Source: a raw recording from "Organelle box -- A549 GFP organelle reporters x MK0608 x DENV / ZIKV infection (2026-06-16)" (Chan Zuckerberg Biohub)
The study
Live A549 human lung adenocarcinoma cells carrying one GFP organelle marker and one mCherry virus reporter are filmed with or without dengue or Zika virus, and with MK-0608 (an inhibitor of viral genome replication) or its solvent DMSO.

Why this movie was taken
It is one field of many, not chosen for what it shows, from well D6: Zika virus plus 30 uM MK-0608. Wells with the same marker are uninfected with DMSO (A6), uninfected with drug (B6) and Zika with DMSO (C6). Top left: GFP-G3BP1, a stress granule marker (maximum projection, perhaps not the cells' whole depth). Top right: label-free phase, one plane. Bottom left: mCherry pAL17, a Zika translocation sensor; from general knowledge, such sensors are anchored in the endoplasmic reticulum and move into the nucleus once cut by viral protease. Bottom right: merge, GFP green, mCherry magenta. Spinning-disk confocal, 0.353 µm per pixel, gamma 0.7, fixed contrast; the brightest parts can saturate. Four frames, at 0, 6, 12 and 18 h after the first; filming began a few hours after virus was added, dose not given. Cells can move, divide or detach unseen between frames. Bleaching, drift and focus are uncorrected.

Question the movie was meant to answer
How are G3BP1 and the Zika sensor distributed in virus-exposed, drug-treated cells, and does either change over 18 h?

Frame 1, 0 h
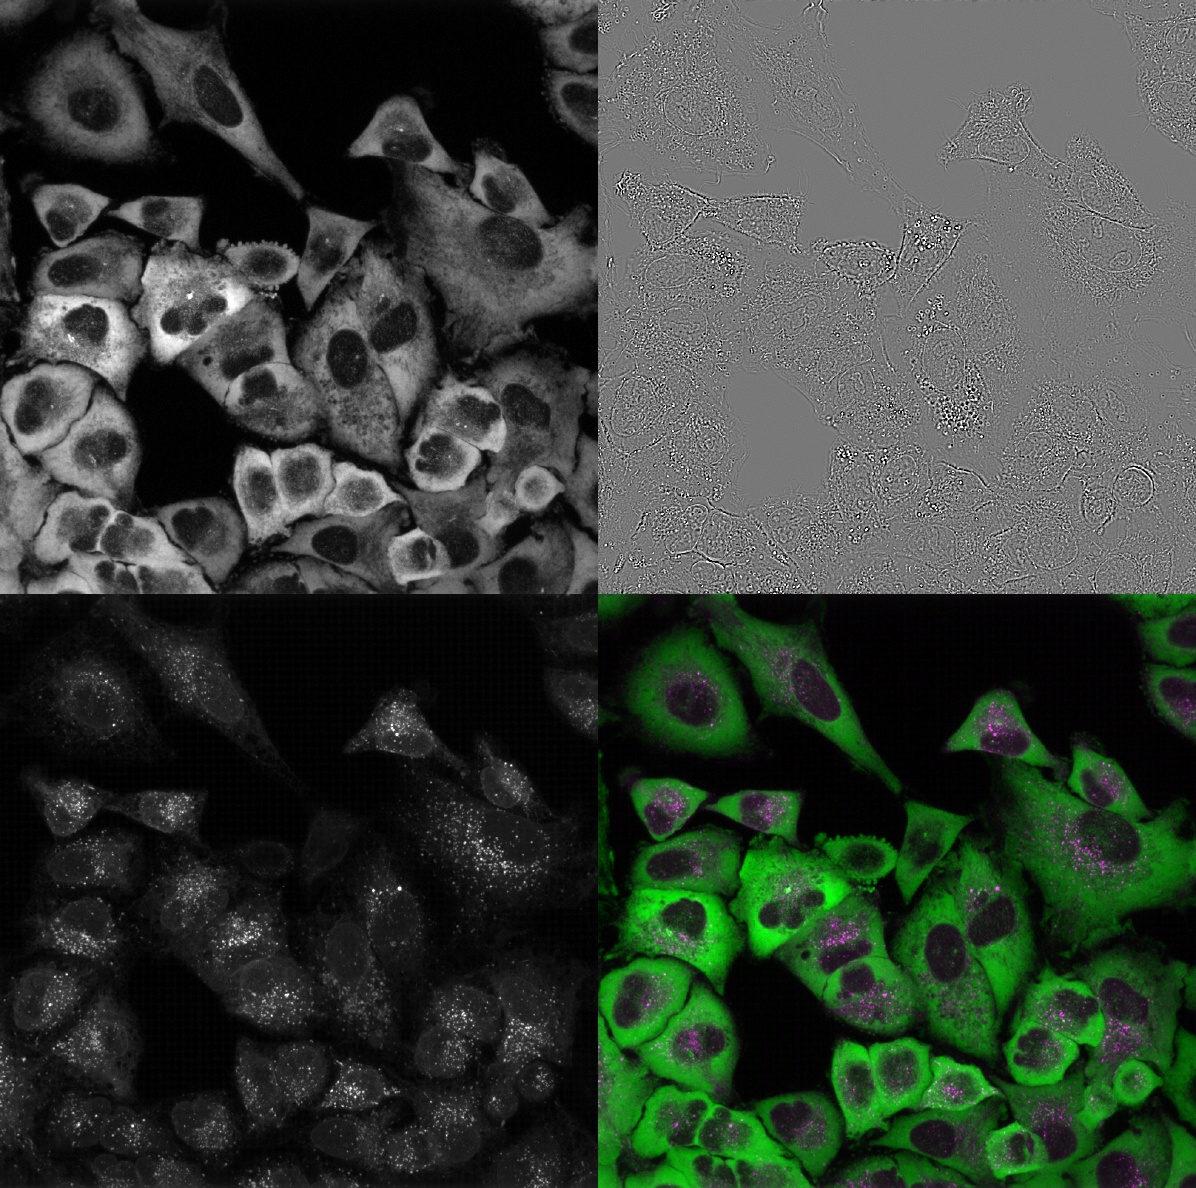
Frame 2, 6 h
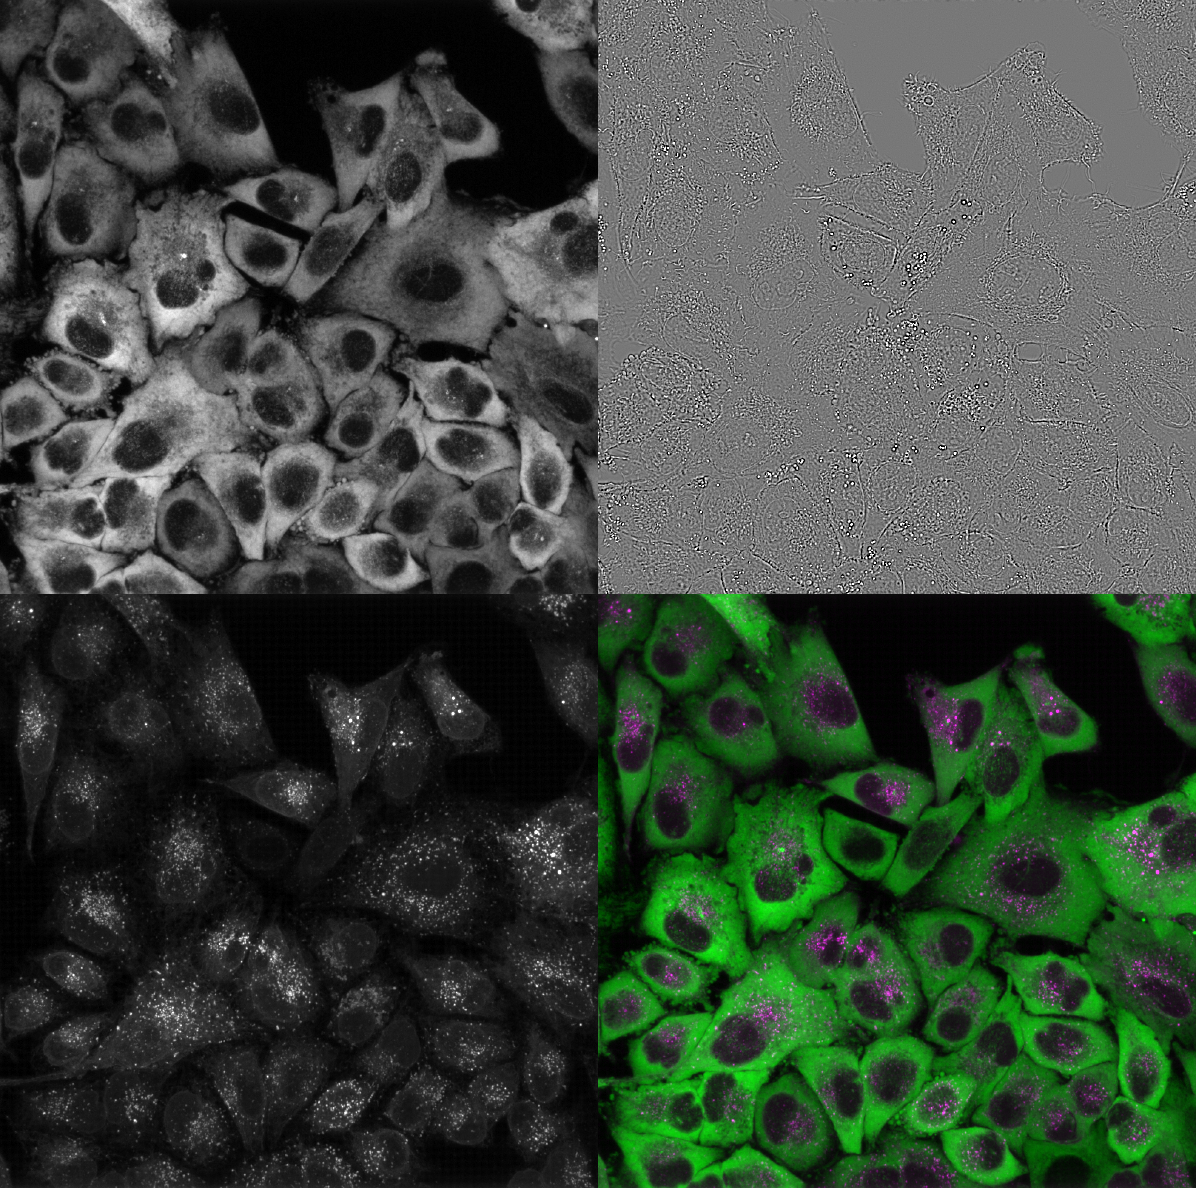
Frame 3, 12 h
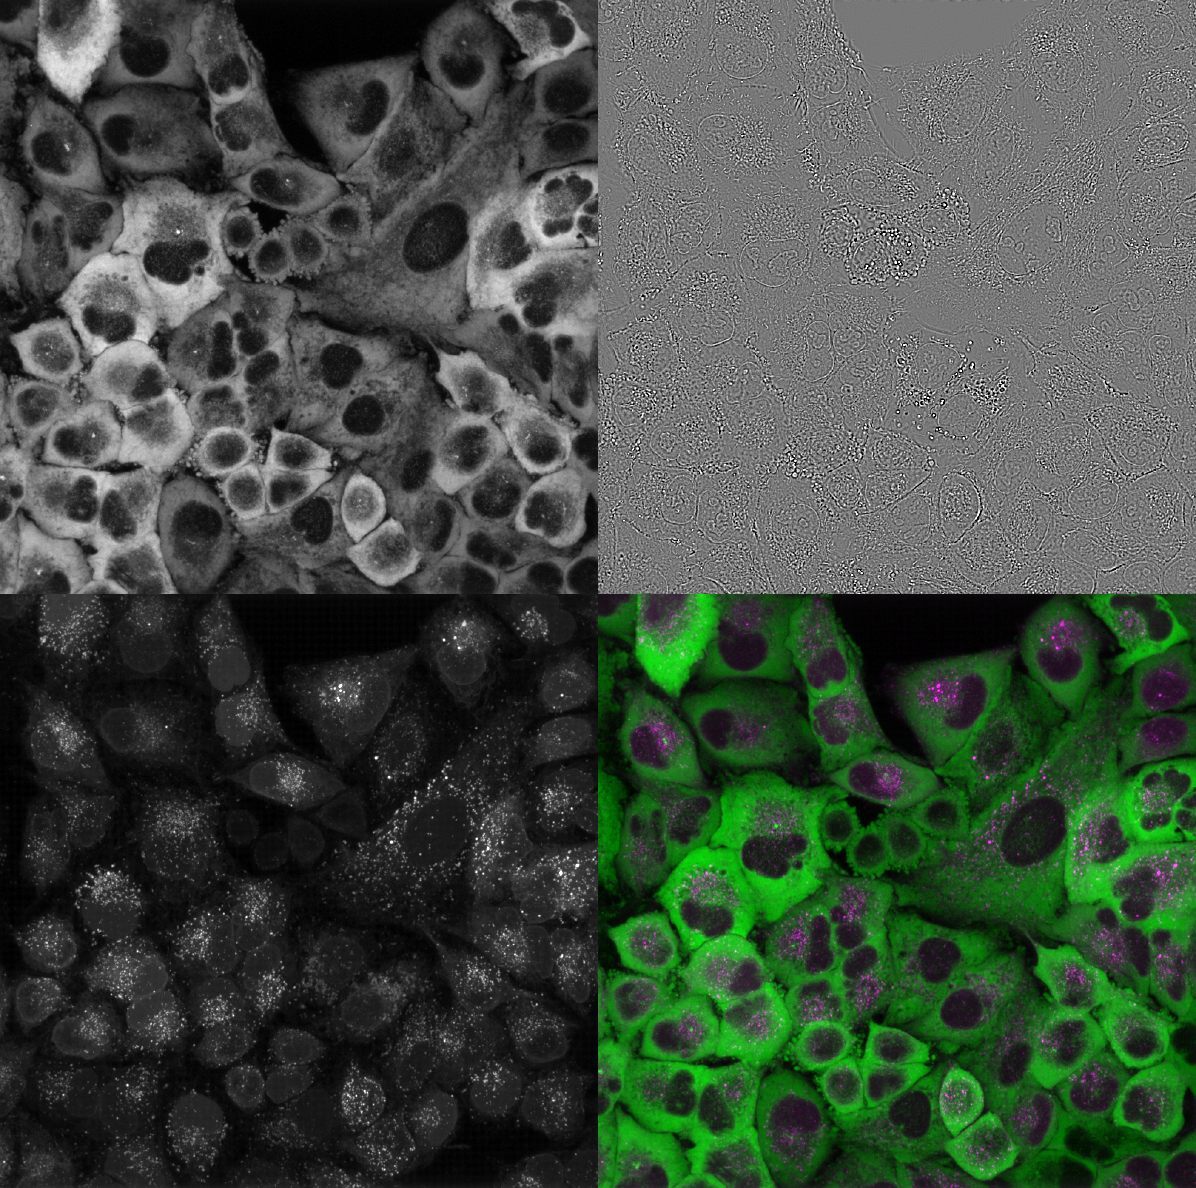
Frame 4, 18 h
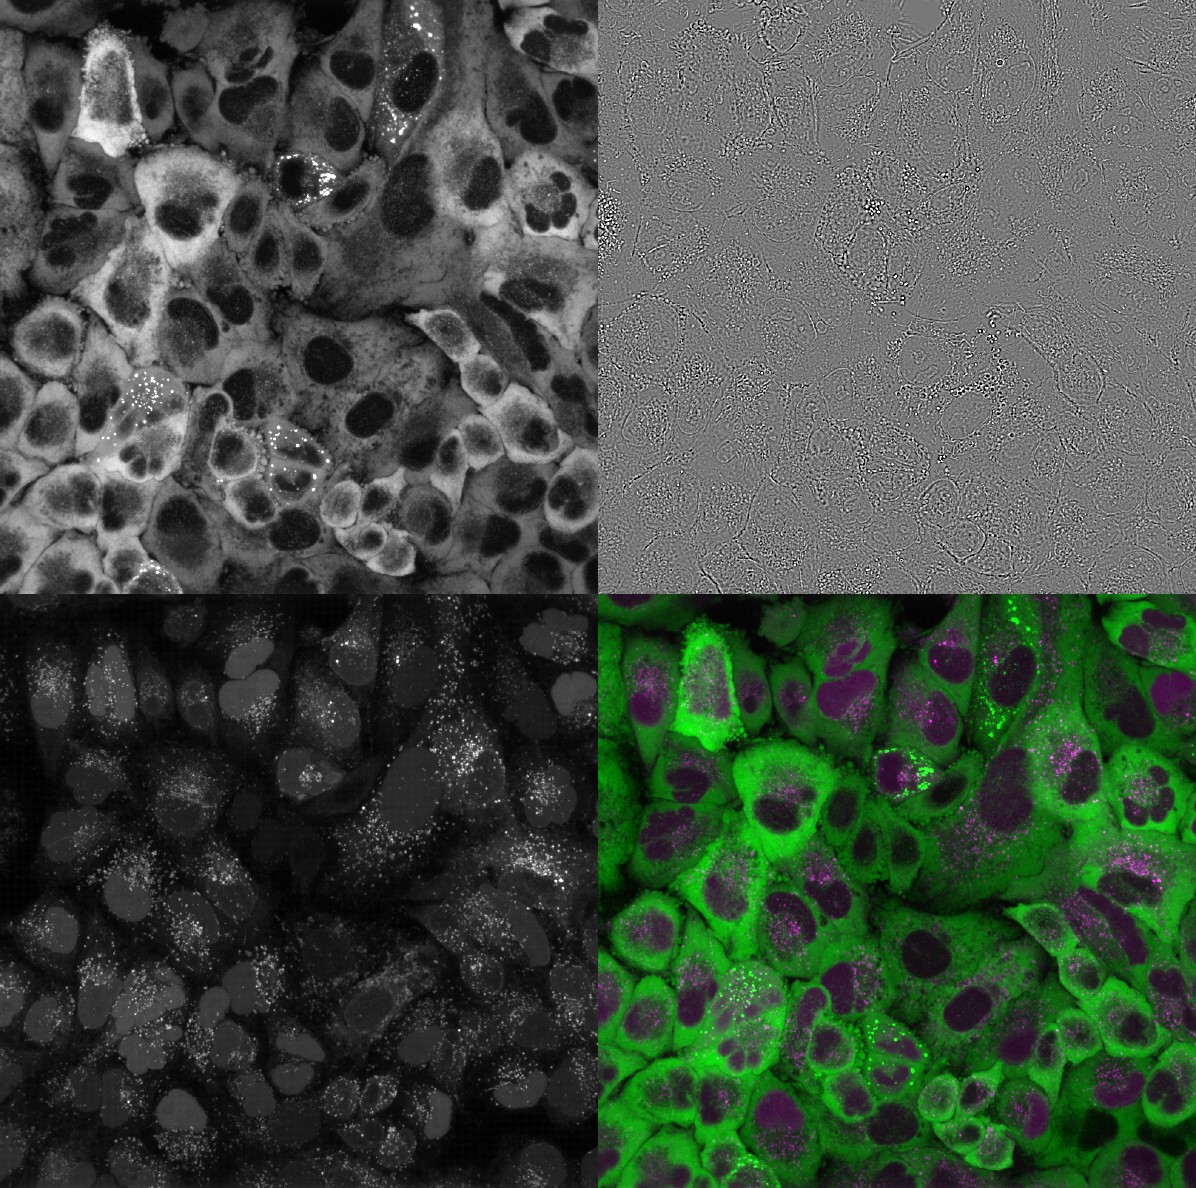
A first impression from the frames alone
A granule-rich cell whose nucleus has little released sensor. The frames show large round G3BP1 foci toward both ends of this elongated cell at 18 h, while its nucleus looks dark in mCherry compared with strongly filled nuclei nearby. Most other granule cells have raised nuclear mCherry. Inference: granules may sometimes form with little prior cleavage, for example by RNA sensing in a cell where viral protease is scarce, or by a paracrine or unrelated stress. Under a polymerase inhibitor, RNA sensing and protease output could come apart. Low sensor expression or nuclear thickness could also explain it. This complicates the idea in the notes that cleavage comes first.

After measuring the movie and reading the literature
Granule cell with dim but probably virus-converted nucleus
A Zika-exposed, drug-treated cell full of G3BP1 granules seemed to lack the nuclear signal that reports viral protease, but in this one cell the nucleus is probably filled, only faintly, most simply because the cell carries little sensor, though partial cleavage is not excluded.

What cannot be tested comes first: there is no stain for viral protein, dsRNA or phospho-PKR, no raw z-stack, and nothing between 12 and 18 h. So infection, protease level and the granule trigger are inferred. The claim concerns one cell.

The first reader saw a granule-rich cell whose nucleus looked dark in the Zika sensor channel and asked whether granules form with little viral protease. The granules are real: 37 foci at 18 h, median 1.1 um, dark in mCherry, and not seen in the likely same cell at 12 h. The nucleus is truly dim, 12.6 units, lowest of 13 granule nuclei in three fields; bright neighbours reach 30-39.

Brightness, however, mixes how much sensor a cell holds with how much is cut. Shape helps. In uninfected fields the nuclear edge carries a bright rim (medians 1.34 and 1.26) and the step across it is small (1.18, 1.30). The target is flat, rimless (1.00) and steps down by 1.83, or 1.74 with a second mask. Among equally dim nuclei this converted shape occurs in 10 of 36 in D6 but 1 of 42 in uninfected fields, and the contrast survives a threshold sweep. The likely 12 h form was similarly dim but had a rim (1.27) and almost no step (1.06).

Several results go against this. The target's step is the lowest of 11 usable granule nuclei (others 2.11-11.44) and is uneven round the nucleus, 0.91 to 2.63. It falls just below a 1.8 cut-off with the second mask. Some 10-14% of uninfected nuclei have as large a step. Simple N/C was already 2.1 at 12 h. So partial or recent cleavage remains a real rival, at 0.22.

A similar cell, dim but clearly filled (step 2.96), is in D6_7. I saw no clearly unconverted granule cell in the four infected movies, partly by eye, and no granule-rich cells in two uninfected ones.

Display could produce the dark look: fixed contrast and gamma compare cells of unequal sensor content. The GFP maximum projection could stack foci from different depths, and how mCherry was projected is unstated, so nuclear thickness may count. Field-average signal would not show any of this.

Nearest print is PMC10830107: about 10% of Zika-infected A549 contain granules. Protease-released nuclear reporters are known (PMC5850402; PMC9640912). Nothing new is established; the apparent exception most likely comes from judging cleavage by raw brightness.

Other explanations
1. Partial or recent cleavage, with granules arising early in conversion. For: lowest step among usable granule nuclei (1.74-1.83 against 2.11-11.44). Against: no rim remains (1.00). About 0.22; it can coexist with low sensor expression and would not break 'cleavage first'.
2. Granules with almost no protease output (the first reader's RNA-sensing idea). For: nuclear intensity equals the uninfected median; 1 of 42 dim uninfected nuclei also passes the test. Against: profile shape; 0 clearly unconverted granule cells seen in four infected movies. About 0.06.
3. Paracrine or unrelated stress. For: none specific. Against: 0 of 2 uninfected movies show comparable granule-rich cells, though uninfected wells do not test paracrine signals. About 0.03.
4. Overlapping neighbour or bleed-through. Against: foci inside the outline and dark in mCherry. About 0.01.

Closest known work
Nearest: PMC10830107 (opened by passages): in A549 24 h after ZIKV about 10% of infected cells contain stress granules, nearly all p-eIF2a positive. Same: granules in a minority of infected A549. Differs: fixed cells, no protease sensor, no polymerase inhibitor. It also says wild-type A549 form RNase L bodies rather than stress granules on dsRNA, so the identity of these foci is open.
PMC5850402 (opened by passages): ZIKV protease-cleavable NLS-GFP reporter in A549, scored as nuclear/total ratio in clones. Same sensor logic; no granules in the passages read.
PMC9640912 (opened by passages): ER-anchored flavivirus reporter, live nuclear entry from about 8 h; no granules in the passages read.
PMC10653888 (opened by passages): PKR-dependent p-eIF2a in A549 after 12 h, peak 24 h.
PMC6613768 (opened by passages): 1-25% of untreated ZIKV-infected Huh7 cells have foci, by marker.
PMC4862633 (opened by passages): 7DMA (the compound MK-0608, from general knowledge) inhibits ZIKV replication.
PMC11236161 (abstract only): NS2B inhibits granule formation.
Left as new: nothing established; pairing granules with the sensor under this inhibitor was not found in print, but this cell is not shown to be an exception.

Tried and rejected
Absolute nuclear intensity as a conversion measure: rejected, cannot separate the target from uninfected nuclei. Automated ring N/C on two halves of the split nucleus (1.05, 1.53): rejected as contaminated by puncta. Hand N/C alone: insufficient, the presumed 12 h cell already gave 2.1. Nearest-centroid matching of granule nuclei: wrong nuclei for most lobed cells; replaced by masks grown from hand seeds, of which two (lobed 125,425 and 175,300) are partial and not used. Worry that the threshold was picked to fit: sweep run, contrast holds. Neighbour overlap and bleed-through: rejected.

